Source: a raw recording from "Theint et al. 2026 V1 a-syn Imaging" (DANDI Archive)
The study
Lewy body dementias involve alpha-synuclein aggregates in cortical neurons and impaired visual perception. The authors inject primary visual cortex (V1) of Thy1-jRGECO1a mice with alpha-synuclein pre-formed fibrils, which seed aggregates, or a control solution, then image the awake mice through a cranial window over the following months.

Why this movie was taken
It is one of many recordings made to measure spontaneous and visually evoked activity. Here the head-fixed mouse faces a black screen, 3 months after injection; the file does not say which injection it got. Two-photon imaging, upper layers of V1. jRGECO1a brightens in neurons and their processes when they fire; it does not report aggregates. Left: fluorescence. Right: rise above baseline (dF/F against each pixel's 30th percentile in the clip, 0% black to +61% white); its faint flickering grain is photon noise. The clip is 59.6 s from a longer recording (raw frames 1988-2587 of 3000, 10 Hz), four averaged per frame, so 0.4 s per frame. Pixels 1.1 µm; each panel about 410 µm wide. Frames were rigidly aligned and smoothed; motion in depth and bleaching are uncorrected. The picture may be rotated or mirrored.

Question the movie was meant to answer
Which neurons or processes change in brightness without a visual stimulus, when, how often, and are any changes shared across the field?

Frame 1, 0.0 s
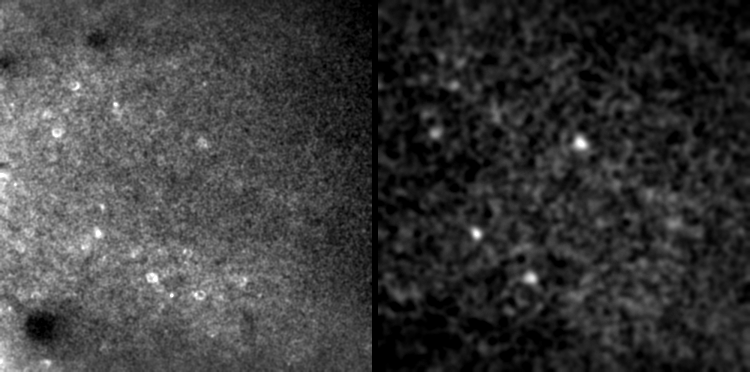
This is the upper part of primary visual cortex in an awake mouse, where excitatory neurons sit in a dense felt of dendrites and axons, the neuropil. Thy1 drives jRGECO1a mostly in projection neurons. Each spike opens voltage-gated calcium channels, and the sensor brightens within tens of milliseconds, then loses half its signal in about 0.1-0.2 s in V1 of these mouse lines (PMC6181368). In 0.4 s frames a brief burst can therefore vanish within a frame or two, and a signal lasting longer implies further spikes. Several somata appear as rings about 10-15 µm across because the sensor carries a nuclear export signal. The diffuse glow between them is neuropil plus out-of-focus light, and the round dark gaps are probably blood vessels, which carry no sensor and absorb light.

With only a black screen, firing must come from recurrent cortical circuits, thalamic input and arousal or movement signals. The recording asks how often cells fire this way and whether they fire together; alpha-synuclein aggregates could alter either, but this animal's injection is unknown.

At this moment three compact, probably somatic sources stand well above their own baselines, and two weaker ones are raised near the upper vessels. Other ringed neurons, including one beside the lowest active cell, stay near baseline, so a bright resting cell need not be firing. The neuropil is also raised, about 7% above its usual low level over upper and lower field alike, so some activity may be shared. The onsets precede the clip, so their synchrony cannot be judged yet.

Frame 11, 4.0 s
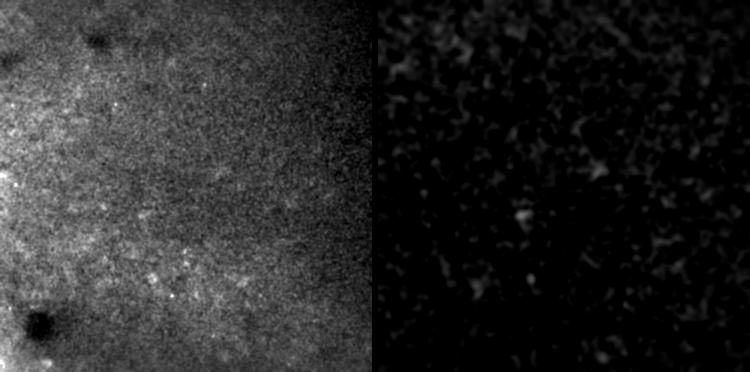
Individual neurons fire here in separate bouts rather than as one volley. The lowest of the three initially active cells gives the clearest event: still bright at 0.4 s, it has dropped back by 0.8 s, starts to rise again near 2.8 s and flares at 3.2 s to the strongest signal so far, while its neighbours barely change. Such a local jump is best explained by a burst of spikes loading that soma with calcium. The upper member of the original three rises again at 1.2 s, the leftmost peaks at 1.6 s with its signal falling over the next two frames, and a soma far to the right brightens at 0.8-1.2 s, so their peaks do not coincide.

The flare has halved by 3.6 s, as calcium clears. At 4.0 s dF/F falls by about 10% across the whole field within one frame. A depth shift could do this, but the lowest cell's ring is still sharp, and the fine bright puncta, which should dim first when the plane moves (PMC7318612), keep their contrast. Reduced calcium in many dendrites and axons at once is therefore at least as likely.

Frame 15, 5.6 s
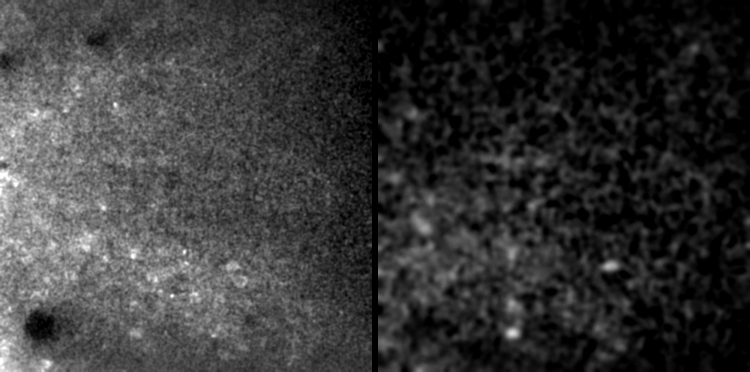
Neurons continue to fire in brief, separate bursts. The cell that flared at 3.2 s, above and to the right of the large lower vessel, fires again at 4.4 s and is largely spent by 4.8 s. A second burst 1.2 s after the first, with its ring in view between them, shows how soon one neuron can be driven again. By then a ringed neuron about 45 µm away has brightened in its turn, and it fades over the next two frames. Such a short sequence could reflect a synaptic link, but one pairing cannot separate that from chance. A small source in the upper left also peaks at 4.8 s.

By 5.6 s two other compact sources rise, one below this group and one to its right. The neuropil recovers across the field at 5.2 s and by 5.6 s is highest in the lower part, probably from calcium in many local dendrites and axons. A wide dip also returned at 4.8 s and reversed within 0.4 s. Fine puncta hold their contrast through it, so a brief shared fall in neuropil calcium is a reasonable reading, although a small shift in depth is not excluded.

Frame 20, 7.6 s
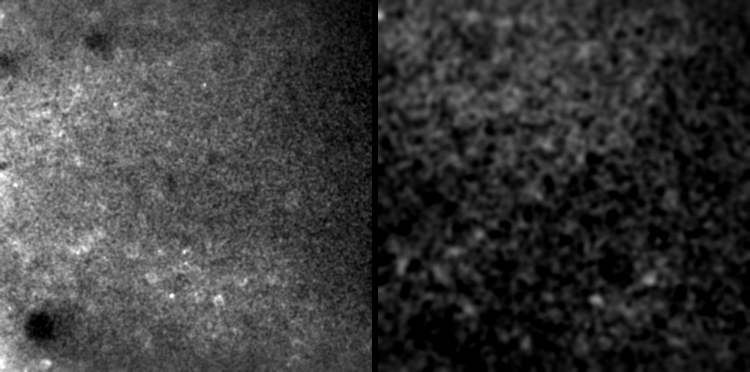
Single neurons keep firing in short, staggered bursts. The clearest is a soma well to the right of the large lower vessel: it brightens sharply at 6.8 s, peaks at 7.2 s and has lost about half its signal by 7.6 s. Its ring is faintly visible before the flare and remains after it, so a spike burst followed by calcium clearance explains this better than a cell drifting into focus. A ringed neuron roughly 75 µm to its left, the one that fired at 3.2 and 4.4 s, rises more weakly at 7.2 s. Earlier, a soma beside the upper vessel is raised at 6.0 and 6.4 s, and two other compact sources stand out at 6.4 s.

The lower-left neuropil lift is gone by 6.4 s, when another wide dip comes and reverses within a frame. At 7.6 s the upper neuropil lifts to about 11% while the lower field eases to about 4%. Unequal calcium in local dendrites and axons could cause this. Brain tilt could too, but fine puncta above and below show no opposite change in contrast, which gives tilt no support.

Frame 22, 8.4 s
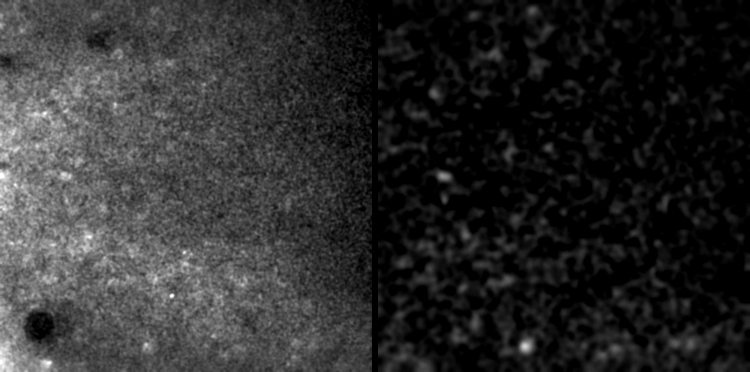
Single neurons continue to fire, and this time at least three far-apart somata are bright in the same frame. The safest event is in a neuron about 120 µm to the right of the large lower vessel. It is faintly raised at 7.6 s, bright at 8.0 s and still bright at 8.4 s; because the sensor clears in a fraction of a frame, that plateau implies continued spiking. At 8.0 s a source just above the upper vessel and a ringed soma below and to its left join it. One is gone and the other much weaker by 8.4 s, when another soma further down the left side brightens.

The shared timing may be chance or a common drive, but several upper rings sharpen at 8.0 s and blur by 8.4 s, so movement in depth could shape those brief rises. The upper neuropil lift weakens at 8.0 s and is gone by 8.4 s, while the lower field stays slightly above its low baseline without recovering. A fall spread over 0.8 s is as expected from calcium leaving many fine processes, so movement is not needed to explain it.

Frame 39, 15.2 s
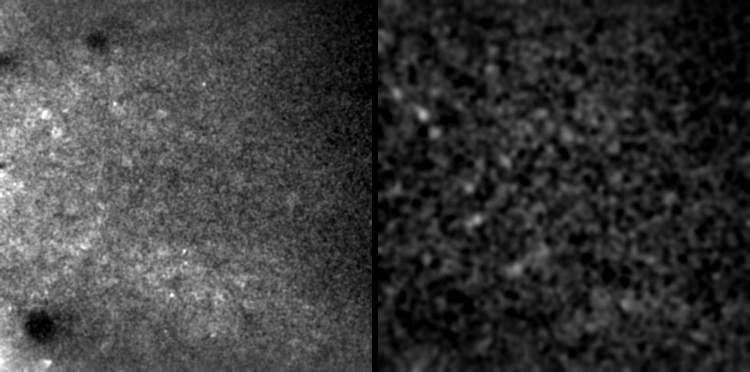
Single neurons keep firing in separate bouts while the wider field swings more slowly. The ringed soma up and to the right of the large lower vessel that fired at 4.8 s fires again: it is up at 8.8 s, peaks at 9.2 s, and declines through 9.6 and 10.0 s, back near baseline by 10.4 s. A bout of more than a second, with the ring in view, points to repeated spikes. Another soma, about 65 µm from it, flares at 12.8 s and is absent in the frames on either side. It rises while nearly everything else is low, so a short burst fits, although a cell passing through focus remains possible.

The low lasts about 2 s, from 11.6 to 13.2 s, longer than the earlier one-frame dips. Fine puncta mostly stay bright through it, so a quieter neuropil explains it better than lost focus. By 14.8-15.2 s the neuropil is raised across most of the field, less around the lower vessel, and two neighbouring rings stand out on the upper left. Arousal-linked or other shared calcium could do this. A thin vertical process, probably a dendrite or axon, also becomes visible, either filling with calcium or entering the plane.

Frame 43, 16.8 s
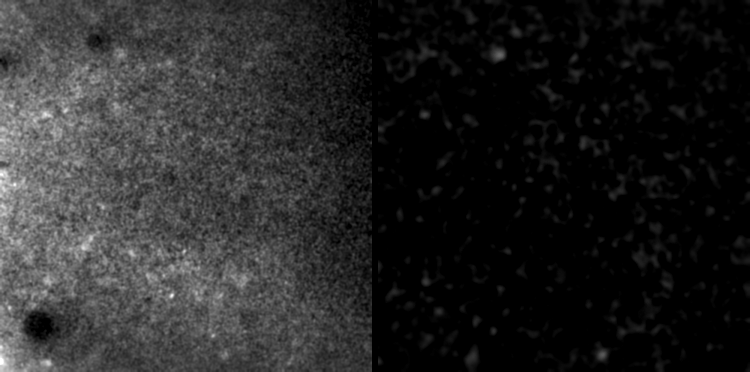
Two neighbouring neurons fire in turn before the whole field drops. The first, about 120 µm up and to the right of the large lower vessel, flares at 15.6 s, is dimmer at 16.0 s and only weakly raised at 16.4 s. It is the leftmost of the cells active at the start, so it fires in separate bouts; its fall is slower than the sensor alone, suggesting a few trailing spikes. A soma about 20 µm away, faintly visible earlier, peaks at 16.4 s. The order could reflect local connectivity, but one pairing cannot show it. A distant neuron near the lower right is also raised at 15.6 and 16.0 s.

The neuropil lift peaks at 15.6 s, about 11% above its low baseline, and weakens through 16.4 s, so shared calcium activity is likely. At 16.8 s dF/F falls below baseline almost everywhere within one frame. This time the remaining rings blur and fine puncta also lose about a fifth of their contrast, so movement probably contributes, and the second soma's disappearance then cannot be timed as clearance. A soma beside the upper vessel was already raised at 15.6 s and holds through the drop, which favours firing over entry into focus.

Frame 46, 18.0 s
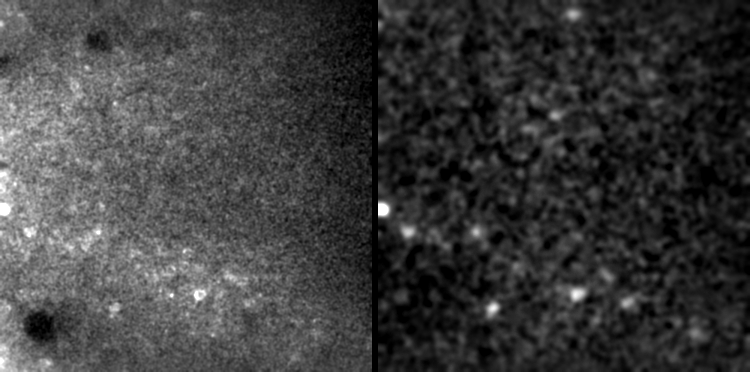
A neuron at the left edge, about 135 µm above the large lower vessel, fires the strongest burst of this interval. Its soma is only a faint ring at 17.2 s, then fills the top of the dF/F scale at 17.6 s and stays there at 18.0 s. That size and persistence, while other rings come and go around it, point to repeated spikes loading the soma with calcium faster than it clears.

By 18.0 s at least five other compact sources are raised, including two somata about 85 and 180 µm to the right of the lower vessel. A common drive could recruit them together, but two somata on the left that are bright at 17.6 s vanish as others sharpen, so changing depth probably shapes this apparent group. The field-wide low had already partly reversed by 17.2 s, again favouring movement over silence. The soma beside the upper vessel is still raised at 17.2 s and gone by 18.0 s, which leaves firing or focus unresolved.

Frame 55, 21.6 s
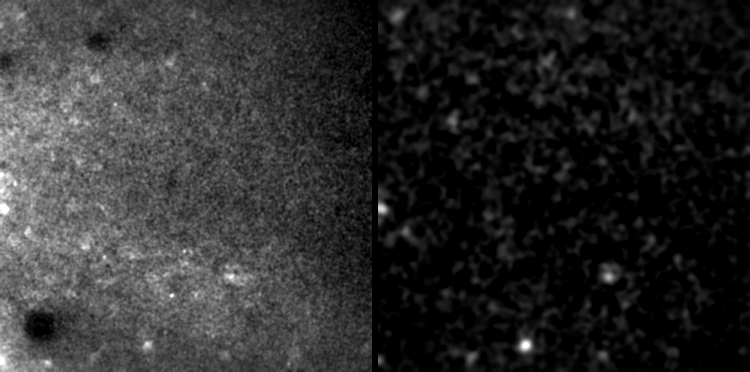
Several neurons now fire together, in the widest overlap so far. At 18.4-18.8 s the left-edge neuron, a soma about 35 µm from it, the ring about 175 µm right of the large lower vessel and two somata below the upper vessel are all bright, six or seven cells in all. Fine puncta hold their contrast, so these are probably real bursts, perhaps recruited by a common drive, while other rings stay quiet. They end separately: the ring right of the vessel is down by 19.2 s with its outline still in view, the left-edge neuron declines until 20.0 s, and its neighbour is raised again through 20.4 s. One soma below the upper vessel brightens again at 20.0 s.

The neuropil lift follows, peaking at 19.6 s about 11% above baseline as another soma, about 130 µm up and right of the lower vessel, flares. It then declines step by step to 20.8 s without loss of focus, which fits shared calcium in dendrites and axons.

From 21.2 s the soma about 120 µm right of the lower vessel, the cell active at 8.0 s, climbs to a peak at 21.6 s while most of the field is low. The left-edge neuron, quiet at 20.4 and 20.8 s, is raised again, probably by new spikes.

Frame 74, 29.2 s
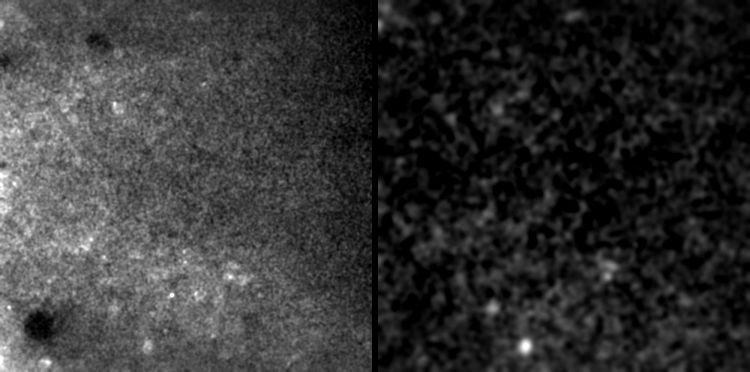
Neurons keep becoming active in small, scattered sets. The left-edge neuron stays raised until 22.4 s, completing a second bout of about a second. At 22.8 s three left-side somata, about 80-130 µm apart, stand out; two appear as newly sharp bodies, so refocusing could contribute. The cleanest burst comes at 23.2 s, in a soma about 100 µm up and right of the large lower vessel: it jumps within a frame and then declines over more than a second, as a burst with trailing spikes would.

The field is mostly low from 24.0 to 27.2 s, with one weak source near the lower right at 25.6 s. Fine puncta stay sharp through most of it and the neuropil later recovers, so quieter cortex explains this better than bleaching or a lasting shift in depth. Two upper-left neighbours about 25 µm apart rise at 28.0 s, one of them already up at 27.2 s. At 28.4 s the neuron that fired at 1.6 and 15.6 s fires again.

At 29.2 s the soma 120 µm right of the vessel is bright again, together with a weaker group up and to its right that was also raised at 21.6 s. Repeated co-firing could explain this, but a return to the same plane remains possible. The lower neuropil also lifts modestly.

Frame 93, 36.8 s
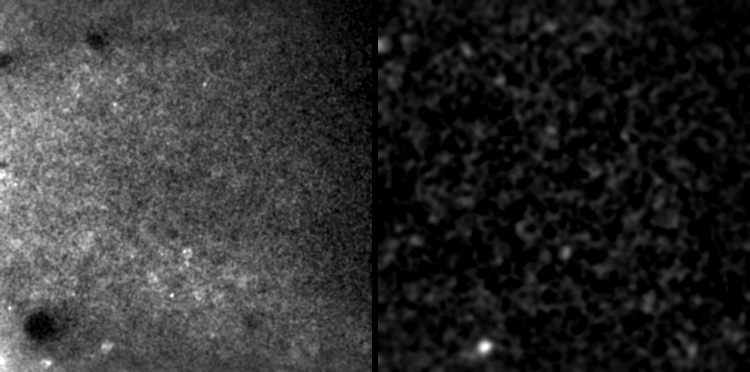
Individual neurons go on firing one after another, and several are cells seen before. The cleanest burst is at 30.4 s, in the ringed neuron about 180 µm up and right of the large lower vessel that fired at 4.8 and 9.2 s. It loses about half its signal in each of the next two frames with its ring in view, so a spike burst and calcium clearance explain the flare. A neighbour about 27 µm away flares at 32.8 s, and a soma near the upper field at 33.2 s.

At 31.6 s the soma active at 15.6 and 28.4 s lights up again. The cell that flared at 3.2 s gives this interval's other strong burst, building at 34.4 s, peaking at 34.8 s and halving by 35.2 s. A neuron about 75 µm right of the vessel climbs from 36.0 s to a peak at 36.8 s, a build-up that suggests repeated spikes.

At 35.6 s part of the weaker group from 29.2 s returns without its bright partner, which argues against obligatory co-firing. The neuropil swings unevenly: at 31.6 s the upper field lifts while the lower stays at baseline, and by 32.8 s the lower is higher. Fine puncta keep their contrast in both halves, so unequal local calcium is at least as likely as tilt.

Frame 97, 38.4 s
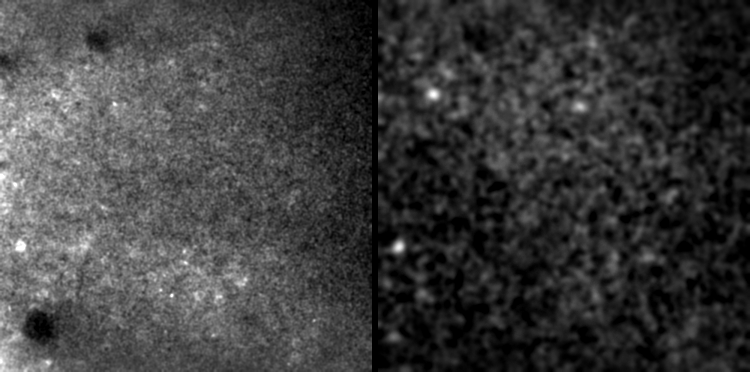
Neurons keep firing in a staggered sequence, and one of them stays active for about a second. The soma about 75 µm right of the large lower vessel is dimmer at 37.2 s with its ring still in view, so calcium clearance favours firing for its 36.8 s flare. By then another soma, about 70 µm above it, has flared, and it has lost more than half its signal by 37.6 s.

A neuron about 150 µm below and to the right of the upper vessel climbs from 37.2 s to a peak at 38.0 s while other sources come and go, which fits repeated spikes loading calcium. It is nearly gone by 38.4 s. With a sensor half-decay of 0.1-0.2 s (PMC6181368), clearance alone can remove most of a signal in one 0.4 s frame, so defocus is not needed: its spiking probably stopped. Several upper-left somata rise together with their neuropil at 37.6 s and mostly fade within a frame, as a short shared burst would, although they appear as new rings and a depth shift remains possible.

At 38.4 s a left-edge soma about 90 µm above the lower vessel and two upper ones brighten as the upper neuropil lifts; with no later frame, firing and refocusing cannot yet be separated.

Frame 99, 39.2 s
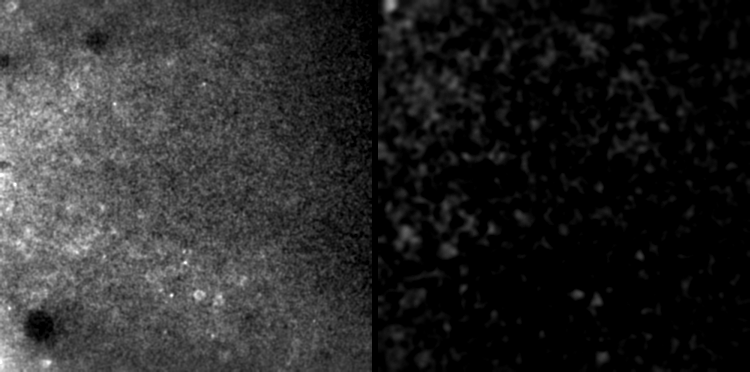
Two separate groups of neurons become active in turn before the whole field drops. The left-edge soma from 38.4 s is still bright but slightly dimmer at 38.8 s, so continued firing now looks more likely for it than a passage through focus. By then a neighbour about 17 µm away has brightened, firing just after it or entering focus; it is gone a frame later. The two upper somata have lost most of their signal by 38.8 s, as a short burst would, though refocusing is possible.

At 38.8 s the neuron about 175 µm right of the large lower vessel flares as a ring; it is the cell active at 18.4 s. Its ring remains sharp at 39.2 s with about half the contrast, which favours a spike burst, although the wide drop lowers its dF/F further.

That drop takes most of the field below baseline within one frame. Because this ring and the fine puncta stay in focus, a depth shift is a weak explanation, and a shared fall in neuropil calcium is more likely. A soma at the upper-left corner stands out despite it; firing or entry into view is unresolved.

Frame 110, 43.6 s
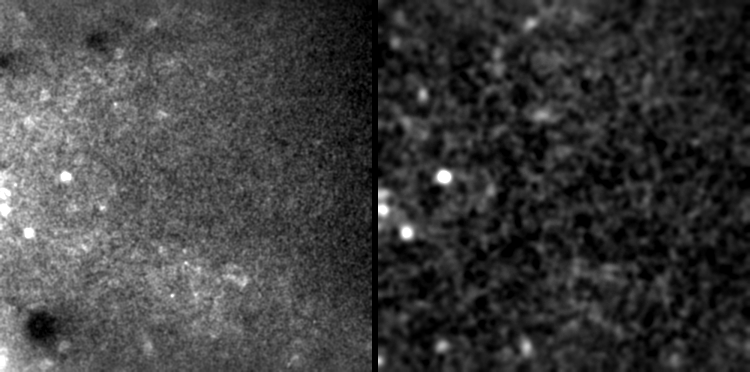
Three neurons on the left side fire together here. Just before, single cells take turns: at 39.6 s a soma well right of the large lower vessel fires, at 40.0 s the left-edge soma 90 µm above the vessel fires again, and at 40.4 s the ring about 175 µm right of it flares strongly, 1.6 s after its last burst.

At 42.0 s no soma stands out. At 42.4 s a left-edge soma about 135 µm above the vessel and another about 75 µm away rise first; a third, about 37 µm from the edge cell, follows over the next 0.8 s, and by 43.6 s all three fill the dF/F scale. A rise sustained at fixed places fits repeated spikes loading calcium faster than it clears. The closer two are the pair active at 17.6-20.4 s, so shared input or recurrent connections could recruit them, though two joint bouts prove neither. The more distant one was faintly raised at 40.8 s without them.

Fine puncta dim at 42.4 s, so refocusing may shape the onset, but they have recovered by 43.6 s when all three peak. The neuropil lifts from 42.8 s to about 9% at 43.6 s as weaker somata appear, consistent with a shared drive. The upper-left corner soma was already gone at 40.0 s.

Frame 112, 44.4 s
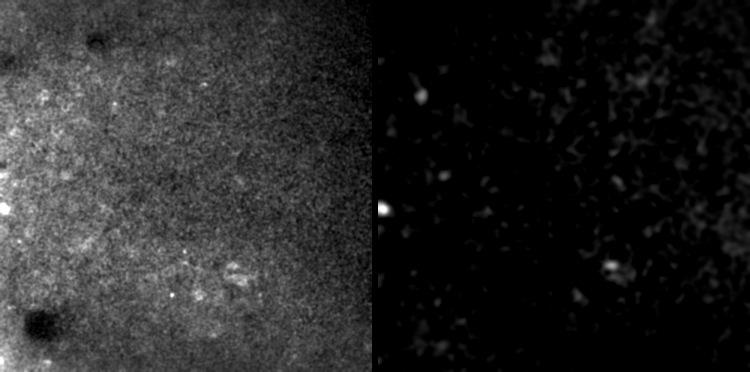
The three left-side neurons that rose together now go quiet one by one, so their shared burst does not bind them to the same duration. The lower member of the close pair dims first, at 44.0 s, and the third is still bright then but only weakly raised by 44.4 s. The left-edge neuron stays near the top of the scale, probably from continued spiking. A common drive could start all three, with different spike counts setting how long calcium stays high.

A separate neuron about 220 µm up and to the right of the large lower vessel flares at 44.0 s. Its soma remains sharp at 44.4 s with less than half the signal, favouring a brief burst and calcium clearance.

The neuropil lift from 43.6 s declines over two frames: the lower field falls first, then nearly all of it by 44.4 s, to below baseline. Fine puncta are at least as sharp at 44.4 s as before, so this is probably a shared fall in calcium as the joint activity ends, rather than a loss of focus. An upper-left soma stays raised throughout, joined at 44.4 s by a short process, perhaps a dendrite.

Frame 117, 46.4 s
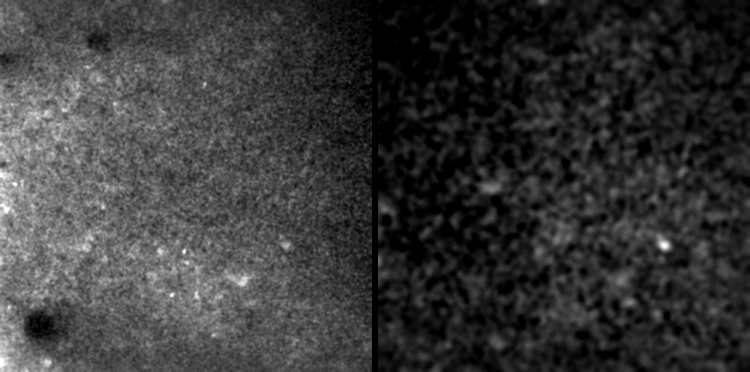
Single neurons keep taking over from one another, and the left-side trio comes apart further. The left-edge neuron stays near its peak through 44.8 s and is only weakly raised from 45.2 s, so its burst outlasted those of both partners. As it fades, the third member, lost at 44.8 s, flares again alone at 45.2 s. New spikes would mean the trio can also fire separately, although its soma sharpens in that frame and may have refocused.

A soma about 48 µm from it peaks at 46.0 s and dims by 46.4 s. The surrounding neuropil does not fall then, which favours a short burst and calcium clearance. In the lower-right cluster, neighbours brighten in turn at 45.2 and 45.6 s. By 46.4 s a neuron about 285 µm up and right of the large lower vessel, the cell active at 0.8-1.2 s and slightly raised at 46.0 s, flares sharply, probably from spikes.

The neuropil lifts from 46.0 s, most in the lower and right field, without a matching volley of somata. Fine puncta keep their contrast, so shared input loading many fine processes is the likelier cause, though a small shift in depth is not excluded.

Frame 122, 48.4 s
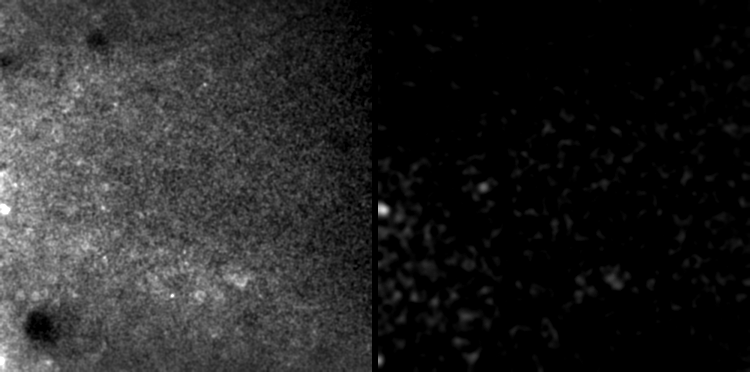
The left-edge neuron that belonged to the earlier trio now fires again, apparently without its partners. No clear rise stands out at its soma at 47.6 s, but it is bright at 48.0 s and stronger at 48.4 s, even though the field swings from raised to mostly below baseline between those two frames. A rise that holds against that drop is best explained by repeated spikes loading the soma with calcium. Neither former partner shows a comparable signal, so this bout also argues against obligatory co-firing.

Before that, a soma in the lower-right cluster, close to the one active at 44.0 s, flares at 46.8 s and is gone by 47.2 s. The neuron that flared at 46.4 s keeps about 40% of its signal at 46.8 s and is spent by 47.2 s. Fine puncta do not change over those frames, so a burst followed by calcium clearance fits better than passage through focus.

The neuropil lift lasts through 46.8 s and collapses by 47.2 s, again with puncta sharp. It returns at 48.0 s almost as strongly and reverses within a frame. These swings therefore look more like shared calcium than lost focus, least securely at 48.4 s, when the puncta dim slightly.

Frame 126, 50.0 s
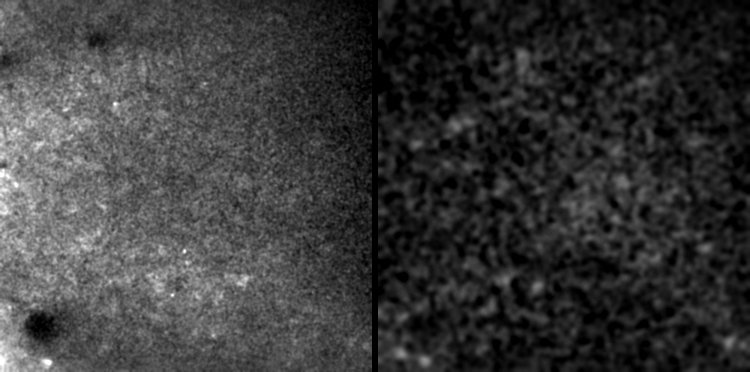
The left-edge neuron's latest bout ends while the neuropil rises broadly. Its dF/F falls from near the top of the scale to little by 48.8 s. The sensor can lose most of its signal in one 0.4 s frame once spikes stop (PMC6181368), so this needs no lost focus, and the soma still stands out from its surroundings with about half its former contrast. It is weakly raised at 49.2 s, perhaps from a few further spikes.

At 49.2 s a soma about 45 µm below the upper vessel brightens briefly, as, weakly, does a lower-right ring, perhaps the cell active at 44.0 s. Both lose their contrast by 49.6 s although the neuropil climbs, which favours short bursts, but refocusing remains possible.

The neuropil lift builds from 49.6 s to about 7% at 50.0 s, strongest in the middle and right of the field, with only weak somatic sources. Thin vertical processes become visible to the right of the upper vessel, at a different place from the one seen at 15.2 s, so they do not mark a return to that plane. With fine puncta steady, calcium in many dendrites and axons, loaded by shared input or arousal, is the better reading.

